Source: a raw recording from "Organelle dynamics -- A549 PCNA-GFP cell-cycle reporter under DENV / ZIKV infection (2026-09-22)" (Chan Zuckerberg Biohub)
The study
Live A549 human lung adenocarcinoma cells, with PCNA endogenously tagged with GFP, were left uninfected (well C2) or infected with dengue (C3) or Zika virus (C4) at MOI 5, with 28 fields filmed per condition. 70,000 cells were seeded per well. Imaging was in 3D on the mantis correlative label-free and light-sheet microscope.

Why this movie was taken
It is one field of the dengue condition in a collection made to follow cell and organelle dynamics during infection; it was not chosen for what it shows. Left: PCNA-GFP fluorescence (white), a reporter of S-phase replication foci and cell-cycle state. Right: label-free phase of the same field, one plane. 91 frames, 30 min apart, from 3 to 48 h after infection; virus was added before filming. 0.227 µm per pixel, so each panel is about 136 by 189 µm. Fluorescence is a projection that may not span the full cell depth, shown at fixed contrast with gamma 0.55; the brightest parts can saturate. No correction for bleaching, drift or focus. No channel reports which cells are infected. Fields of a well may overlap, so they are not independent replicates.

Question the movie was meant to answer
How, if at all, do PCNA signal and pattern, cell division, cell shape and survival change over time in a dengue-exposed culture?

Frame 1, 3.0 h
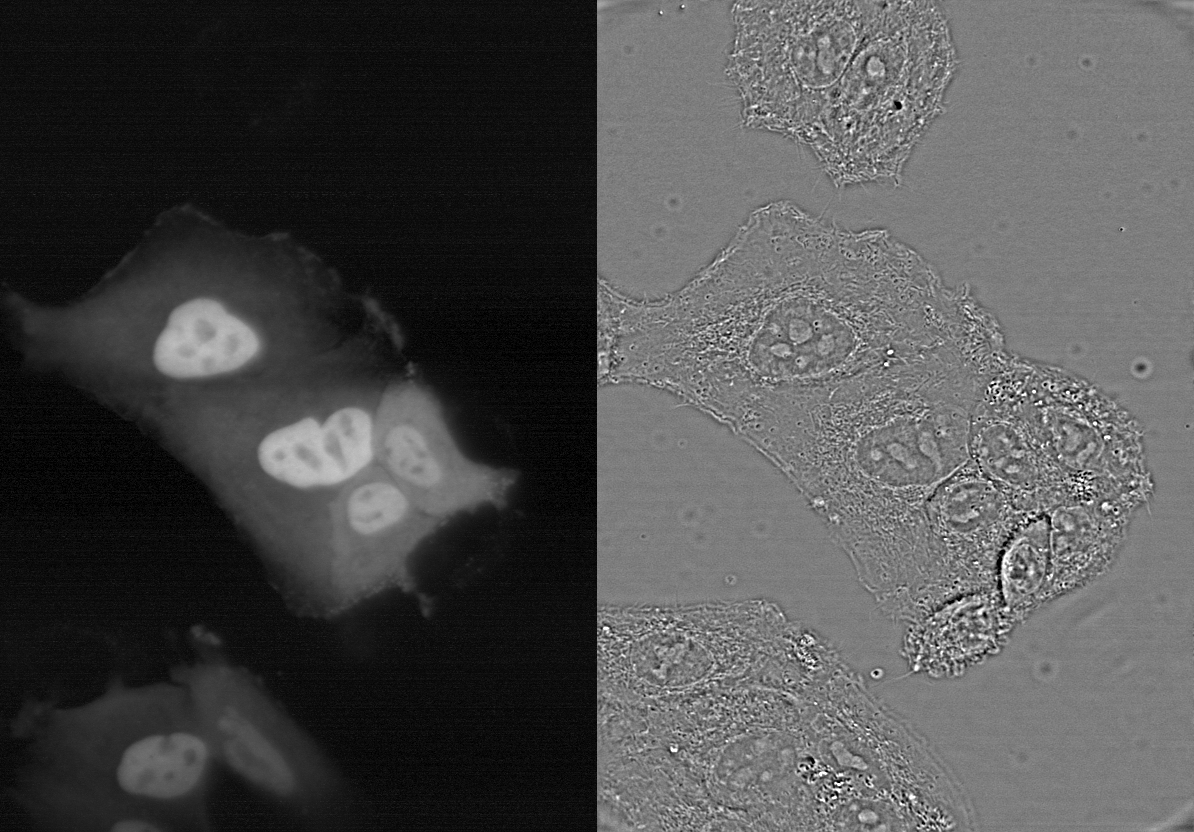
These A549 cells are epithelial-type lung carcinoma cells that spread on the substrate and grow in small islands. PCNA, the sliding clamp that holds DNA polymerases on their template, is tagged at its own gene. In cycling cells it is diffuse in the G1 nucleus, gathers into replication foci in S phase, becomes diffuse again in G2, and disperses through the cell at mitosis. Dengue is a plus-strand RNA virus that replicates on ER membranes in the cytoplasm, so it does not need the host's replication forks. Any effect on PCNA would probably be indirect, through stress, cell-cycle arrest or death.

At 3 h the culture looks healthy: cells are flat, with ruffled or spiky margins and clear nucleoli, and none is plainly in mitosis. PCNA fills the labelled nuclei smoothly except for the nucleoli, with no distinct foci, which fits G1 or G2, or early S with foci too fine to resolve. Two large cells, one with a deeply lobed nucleus, hold the most nuclear PCNA, perhaps because they are in G2 or polyploid. Two smaller neighbours have dimmer nuclei and relatively more cytoplasmic PCNA. Several cells, including the upper pair, show almost no PCNA signal, so the reporter is uneven across the population. Nothing here identifies infected cells, and visible damage would be unexpected this early.

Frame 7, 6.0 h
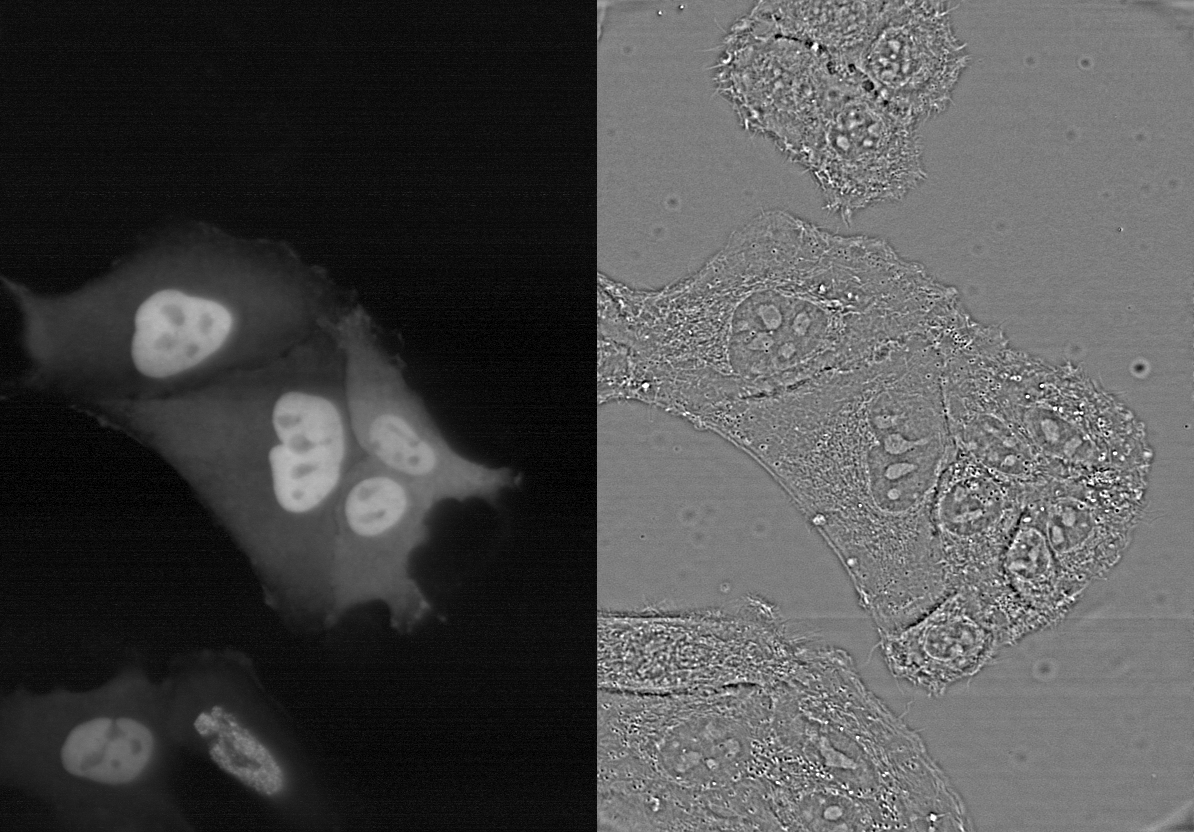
The culture is still cycling. In the elongated cell of the lower island, PCNA is diffuse until 3.5 h, then gathers into many foci by 4.0 h; these persist, brighter and more clustered by 6.0 h. Meanwhile its cytoplasmic PCNA falls by roughly two thirds as the nuclear level rises by about 70%, so the cell is moving its soluble clamp into the nucleus. The clamp is probably loading at active replication forks as the cell enters S phase, which would place its earlier smooth nucleus in late G1. Neighbouring nuclei stay smooth, so a focus shift is unlikely, though PCNA recruitment to DNA repair cannot be excluded.

In the upper, reporter-dim pair, one cell rounds up on retraction fibres at 4.5 h and is two daughters by 5.0 h, which have spread with distinct nucleoli by 6.0 h. Its partner rounds at 5.5 h and has flattened by 6.0 h, probably after dividing too; such close timing would suit sister cells.

The lobed nucleus turns within its spread cell without forming foci, probably under cytoskeletal forces. No cell dies, and infection status remains unknown.

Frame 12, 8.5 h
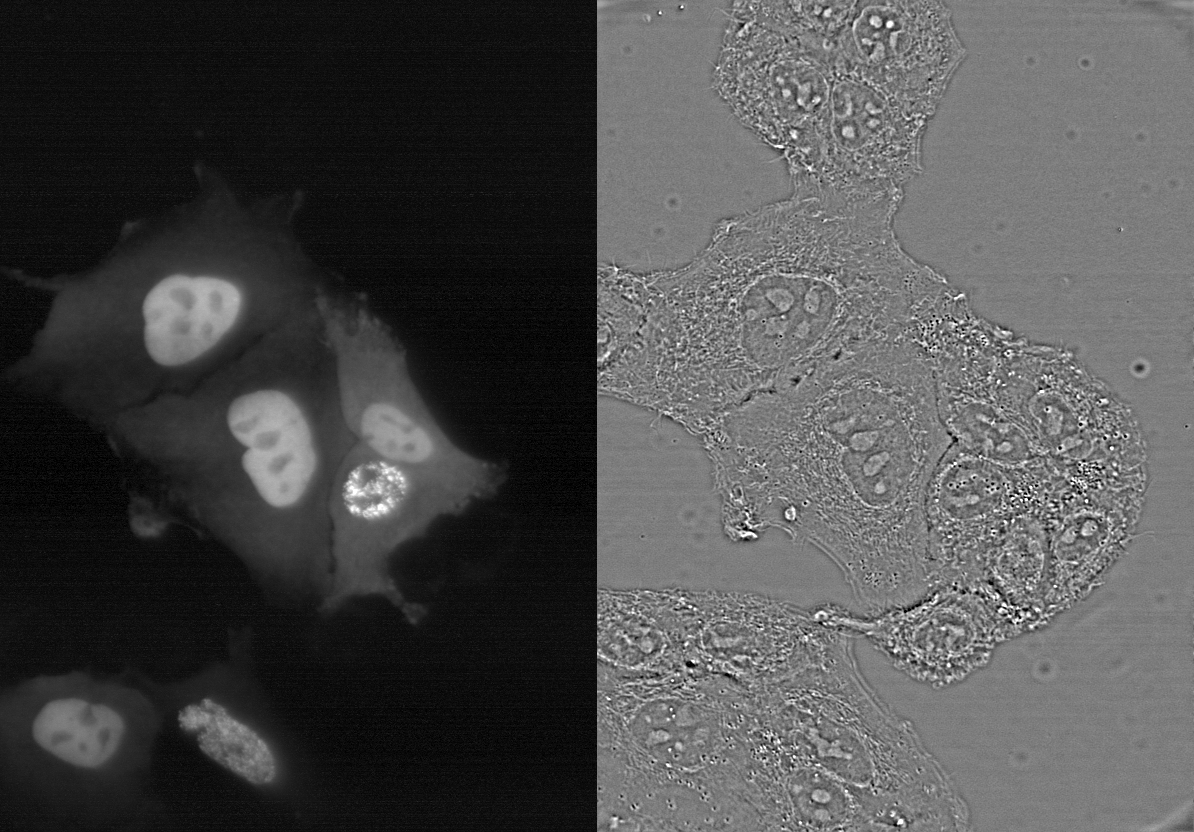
The cells are still entering S phase and completing mitosis 8.5 h after virus was added. In the central island, the rounder of the two small nuclei keeps PCNA diffuse through 7.5 h, turns faintly granular at 8.0 h and is packed with bright foci by 8.5 h. It is probably crossing from G1 into S as the clamp loads at firing origins. Its neighbour stays smooth, so the two are not in step. The elongated cell below has held foci for about 4.5 h, which favours sustained replication over brief repair.

A reporter-dim cell on the edge of the lower island is seen in late cytokinesis at 6.5 h, as two round daughters joined by a bridge; they have flattened by 7.0 h. The upper island now has four nuclei, supporting its second division. Dim cells that divide presumably rely on untagged PCNA.

The large lobed-nucleus cell extends a ruffling protrusion, retracts it, then extends another. Spreading cells link the islands from 8.0 h. None dies, and no viral effect is evident.

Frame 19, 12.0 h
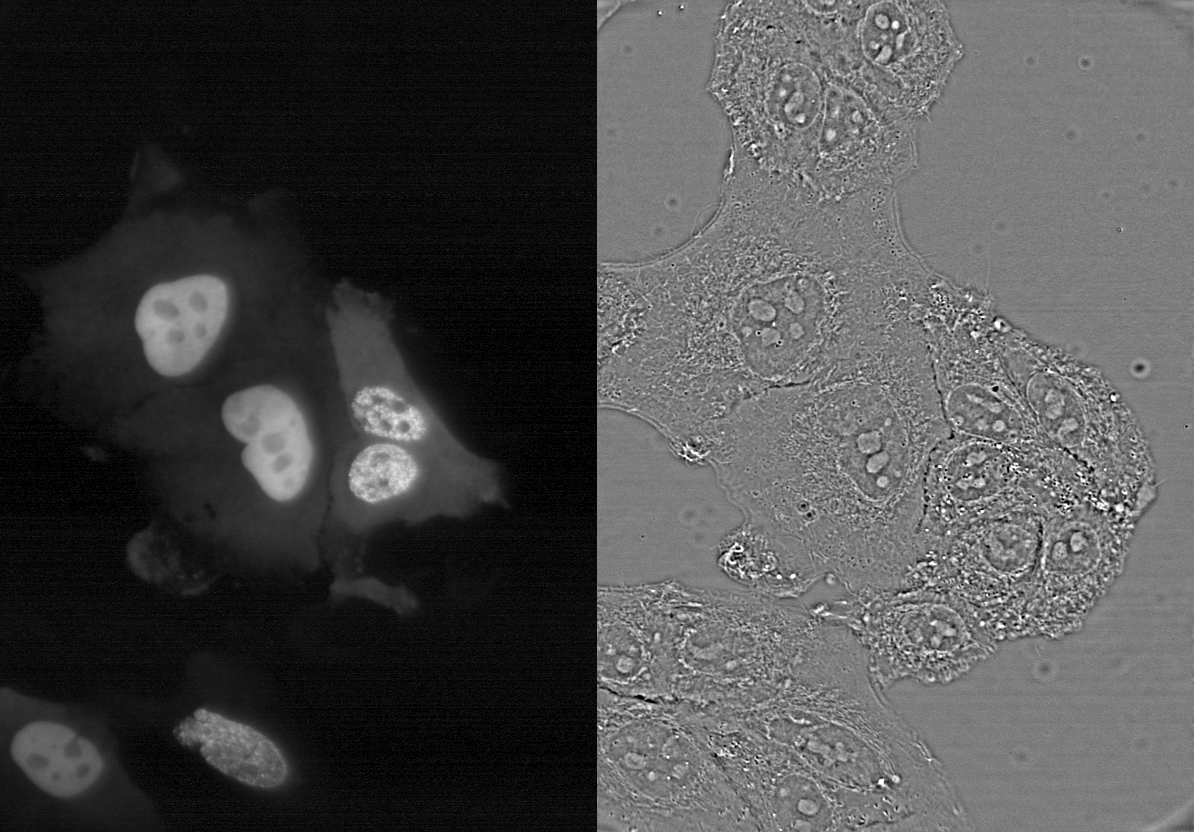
The second small cell of the central island has now entered S phase, about 2 h after its neighbour. Its PCNA is still diffuse at 10.0 h but is gathered into bright foci by 10.5 h, and these persist at 12.0 h. The similar reporter level and small lag would suit sister cells, but their division was not filmed. In the cell that started first, coarse clusters give way to finer foci spread through a larger nucleus, probably as successive sets of origins fire and DNA content grows. The elongated cell below has kept foci for about 8 h, a plausible length for S phase.

The two large nuclei have stayed smooth for 9 h without foci or mitosis. That weakens an ordinary G2 reading and favours a long G1 or an arrest, possibly in polyploid cells; since they were smooth from 3 h, this need not be viral.

The lobed-nucleus cell withdraws its ruffle by 9.5 h and extends another at 12.0 h. No cell visibly divides or dies.

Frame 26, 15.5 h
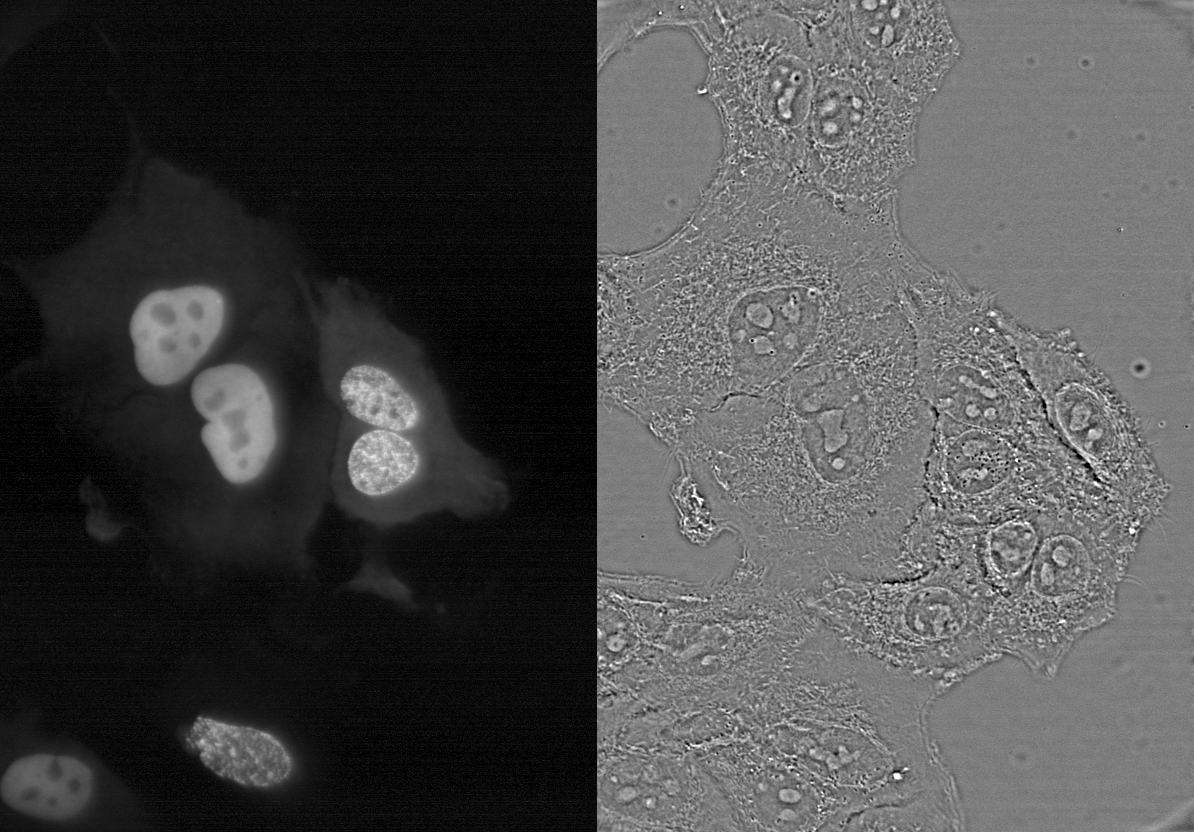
The three replicating cells move through S phase rather than stalling at its start. In the second small cell to enter, PCNA shifts from dense foci around large, clear nucleoli at 12.0 h to finer, more widely spread foci by 15.5 h. Its earlier-starting neighbour becomes rounder and fills with finer foci, and by 15.5 h a thin line of PCNA marks the edge of its nucleus. The elongated cell below has kept foci for about 11.5 h and also has a marked rim. In other human cells, replication shifts from the interior to the nuclear periphery in mid S phase (PMC3447815), so both cells are probably past early S. The elongated cell may be slow, since S phase in that HeLa study averaged 7.2 h, but viral stress cannot be inferred from one cell.

The large nuclei remain smooth after 12.5 h. The lobed one moves toward its neighbour, and two of its nucleoli appear to join by about 14 h, perhaps by liquid-like fusion, although rotation could mimic this. Its cell withdraws the ruffle by 13.0 h and extends a small new one from 15.0 h. No division or death is visible.

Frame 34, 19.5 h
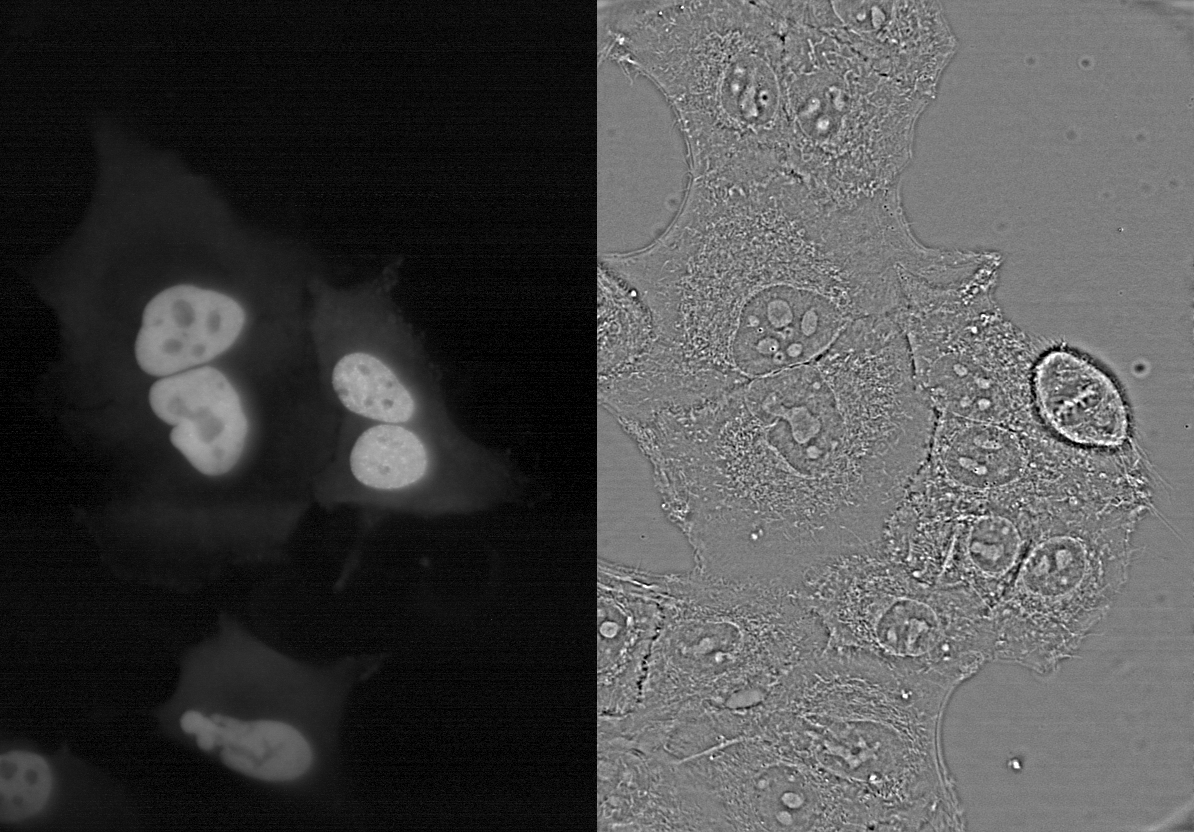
The three replicating cells unload PCNA from chromatin within about 1.5 h of each other. In the elongated lower cell, foci present since 4.0 h grow fewer and coarser through 18.5 h, a late-S look, then are gone by 19.0 h, giving about 15 h of foci. S-phase exit probably released the clamps. At the same time cytoplasmic PCNA jumps from near background to about a quarter of the nuclear level. The nucleus also carries a focus-free bulge that is dim at 17 to 18 h, begins to fill by 18.5 h and holds as much diffuse PCNA as the nucleus at 19.0 h. A brief leak through this herniated envelope may have let freed clamps escape, but most PCNA stays nuclear, so any breach was small or soon resealed. Mitosis is unlikely, since the nucleus stays distinct.

In the central pair, focus contrast climbs and then collapses by about two thirds, at 17.5 h in the oval nucleus and by 18.5 h in the round one, about 7 and 10 h after onset. Both are probably leaving S phase, with faint granules remaining.

A reporter-dim cell at the island's edge is still elongated at 19.0 h, then rounds up on retraction fibres with an apparent metaphase plate by 19.5 h, so mitotic entry continues. The large nuclei stay smooth, and the lobed-nucleus cell has withdrawn its ruffle. No cell visibly dies.

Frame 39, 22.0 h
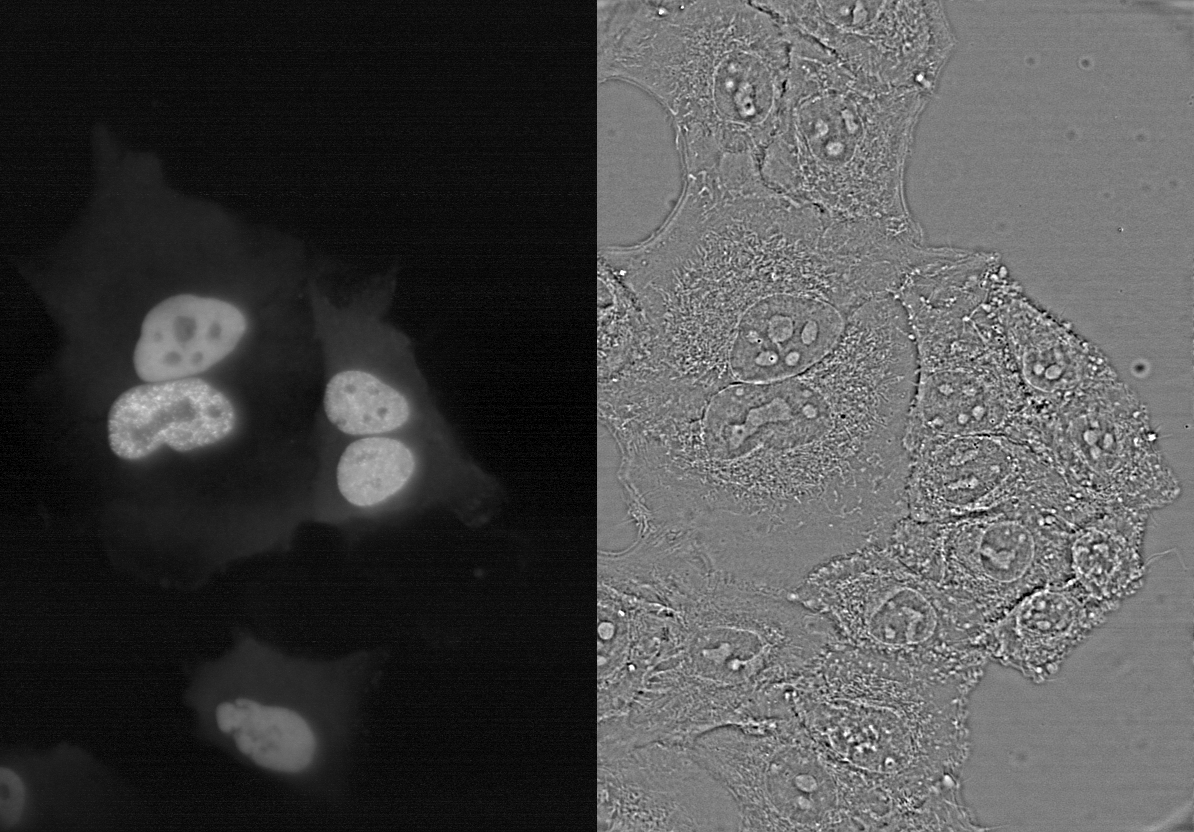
The cell with the large lobed nucleus has entered S phase. Its PCNA is still diffuse at 20.0 h, is packed into bright foci by 20.5 h and becomes a finer, more even pattern by 22.0 h. The clamp probably loads as many origins fire, then moves to new sites as replication proceeds. This corrects my suggestion of arrest: the cell was more likely in a long G1, though its DNA content is unknown. The adjoining large nucleus stays smooth. Nuclei sharing a cytoplasm usually start S phase together, so these two probably belong to separate cells.

Mitosis also continues among reporter-dim cells. The metaphase cell has split into two by 20.0 h, and its daughters are flattening by 20.5 h. A neighbour still flat at 20.5 h reaches apparent metaphase by 21.0 h and divides by 21.5 h; its daughters are respreading at 22.0 h.

The central pair keep only faint PCNA granularity, probably as replication winds down. The elongated lower cell remains diffuse and undivided. None visibly dies, so dengue exposure has not blocked S-phase entry or division here.

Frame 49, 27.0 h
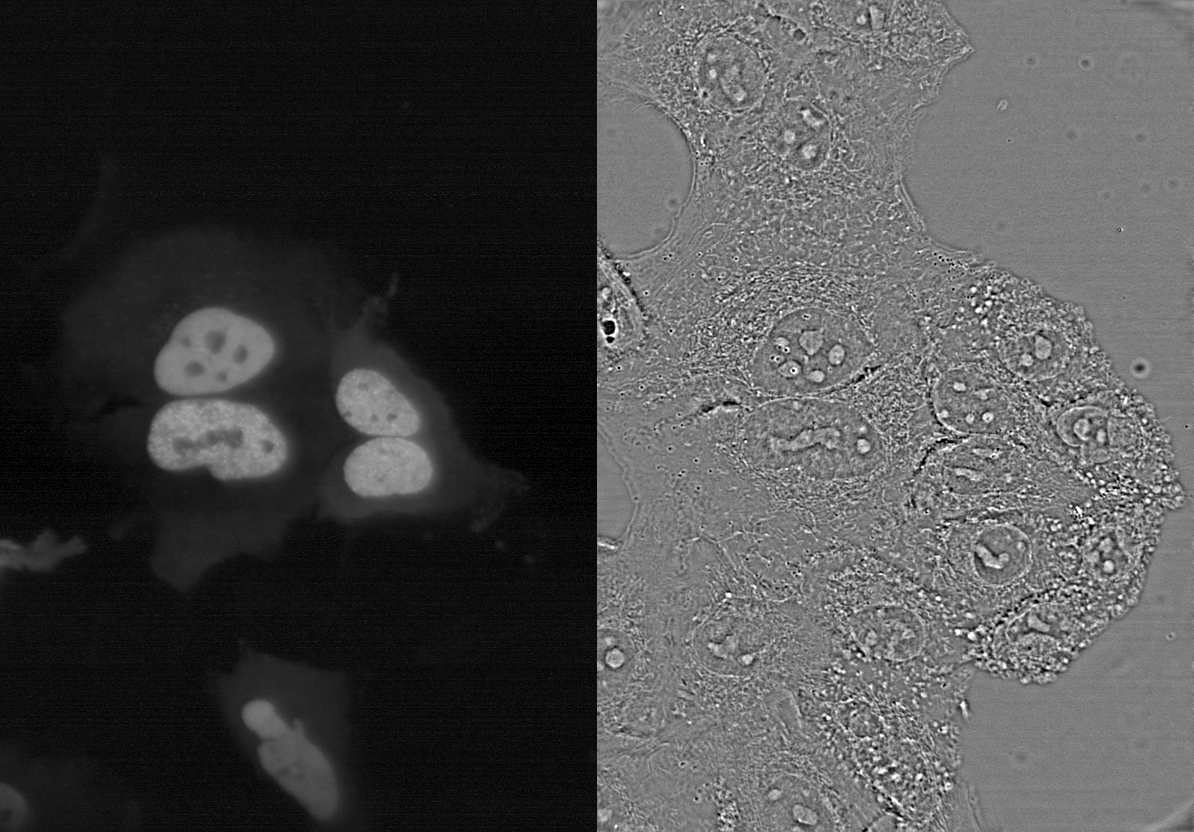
The cell with the lobed nucleus is progressing through S phase: about 6.5 h after its PCNA foci appeared, they have become finer and less contrasted across an enlarging nucleus. Its partner stays smooth. By 27.0 h a cleft has opened between the two cells, strengthening the case that they are separate cells, each with its own cycle timing.

The central pair has neither divided nor become fully diffuse. Their faint PCNA granularity has barely changed for 8 h, at well under half its S-phase contrast yet still nearly twice that of the smooth neighbour. Most clamps are therefore probably unloaded, with a minority still held at late-replicating or damaged sites.

In the elongated lower cell, the nuclear bulge becomes a rounded bleb on a narrow neck, brighter in PCNA than the thinning main body. This fits a nuclear hernia, probably under cytoskeletal compression. The same cell becomes crowded with coarse granules from about 22 h, perhaps lysosomes, other vesicles or lipid droplets. Hernia and granules together suggest a stressed cell, but neither is specific to dengue. No cell visibly divides or dies.

